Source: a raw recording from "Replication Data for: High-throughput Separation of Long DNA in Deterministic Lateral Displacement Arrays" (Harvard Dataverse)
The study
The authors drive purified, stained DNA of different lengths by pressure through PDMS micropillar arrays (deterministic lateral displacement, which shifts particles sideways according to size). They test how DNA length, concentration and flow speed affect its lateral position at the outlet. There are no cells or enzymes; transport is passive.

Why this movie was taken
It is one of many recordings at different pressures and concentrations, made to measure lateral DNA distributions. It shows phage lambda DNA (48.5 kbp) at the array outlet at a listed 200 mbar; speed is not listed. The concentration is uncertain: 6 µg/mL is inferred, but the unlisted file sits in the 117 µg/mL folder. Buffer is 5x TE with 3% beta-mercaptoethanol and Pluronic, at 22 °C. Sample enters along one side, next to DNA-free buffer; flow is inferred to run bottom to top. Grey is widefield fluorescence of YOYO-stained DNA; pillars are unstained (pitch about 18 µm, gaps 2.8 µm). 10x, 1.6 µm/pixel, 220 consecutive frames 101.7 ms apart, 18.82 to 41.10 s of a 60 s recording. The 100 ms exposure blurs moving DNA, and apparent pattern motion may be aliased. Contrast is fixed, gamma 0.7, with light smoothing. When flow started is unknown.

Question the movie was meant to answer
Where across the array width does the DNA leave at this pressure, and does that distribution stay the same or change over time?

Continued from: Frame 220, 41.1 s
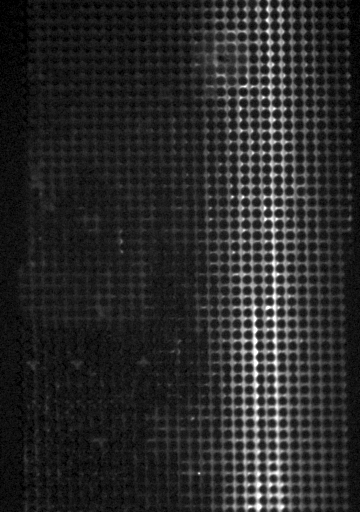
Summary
Pressure-driven flow carries flexible lambda DNA through pillar gaps wider than a relaxed coil. Lateral position should therefore depend on how flow stretches the chains and whether they interact. YOYO fluorescence shows DNA in one off-centre band from the first frame (18.8 s), with dimmer DNA reaching the nearer wall and little DNA in the opposite half. DNA-rich lanes enter repeatedly, with core lanes at about 19.2, 22.5, 27.1 and 29.8 s and fresh lanes near 33.3, 35.2, 36.3, 38.4 and 40.7 s, without a regular period. More even profiles separate some of them (26.1, 31.7, 37.9, 40.5 s). Lanes mostly travel two to four rows per exposure, about 0.4–0.5 mm/s on average in the core; these displacements add up steadily over several exposures, so they are not aliased. Changes therefore appear upstream first and reach the outlet later. The inner edge moves in and out by one to three columns, while the outer limit barely changes. Isolated objects creep along beside the pillars, and several step sideways to the next column and then speed away. Bridges recur around a fixed defect near the outlet.

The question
Partly answered. DNA leaves in one band well to one side, centred about 72% of the way across from the DNA-poor wall, with its densest part at roughly 60–85%. Near the outlet the band's centre wanders by only about 0.14 column (standard deviation, 2–3 µm) and does not drift over these 22 s. The distribution inside the band does not hold. Near the outlet, DNA is broad at 18.8 s, narrower on its inner side at 22.4 s, dominated by one lane at 30.7 s, wide again at 35.7 s and concentrated farther outward at 41.1 s. The recording cannot show whether flow had settled beforehand, what causes the fluctuations, or how they depend on pressure or the uncertain concentration. Brightness is also not a calibrated DNA amount.

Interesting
First, neighbouring lanes strengthen independently (22.5–23.3, 35.2–36.9 s). Single lanes vary by some 13–30%, with almost no correlation between neighbours, while the whole band entering the view varies by only 6–8%. DNA is being redistributed among lanes rather than simply supplied in pulses. Sister recordings at 117 µg/mL are nearly steady at 10 mbar (about 1% per lane) and fluctuate more at 50 mbar (5–10%). Other work reports flow-rate-dependent concentration waves in lambda DNA at 400 µg/mL, about four times overlap (PMC10893274). Elastic instability among stretched chains is therefore plausible, but uneven lateral supply remains possible. I am sure of the pattern, not the cause. Imaging inlet and outlet together, with tracer beads and a dilution series at fixed pressure, would separate these.

Second, single objects show the displacement mechanism itself. Some stay against the outer side of one lane for tens of rows, creeping at one to two rows per exposure, as in bumping mode (31–32 s, 39.8–41.1 s). Others nearly stop, slip between two pillars, and race off in the next lane at four to seven rows per exposure, as in zigzag mode (20.9–21.3, 27.7–28.0, 38.0–38.4, 39.6–39.9 s). Lane patterns do something similar: they appear near the outlet first in their own column and then one column outward, so part of the outward shift downstream may be zigzag stepping. Confidence is high for the steps, moderate for the lanes. Faster imaging at higher magnification would give the fraction in each mode.

Third, dense-core lanes move about half as fast as DNA on either side of the band (2.5–3 against 5.5–6 rows per exposure). A more viscous core could explain this, but so could lanes of DNA riding close to the pillars. Confidence is high for the contrast, low for its cause; tracer velocimetry with much shorter exposures would test it.

Fourth, the haze is a blocked group of pillars present in other recordings of this array, and the fixed speck has a counterpart at the same place in one of them. Bridges and brief outlines at the haze (23.0, 39.8–40.5 s) are mainly DNA diverted round the defect; lasting snagging is not shown. Transmitted-light images of the pillars would settle the defect's nature.

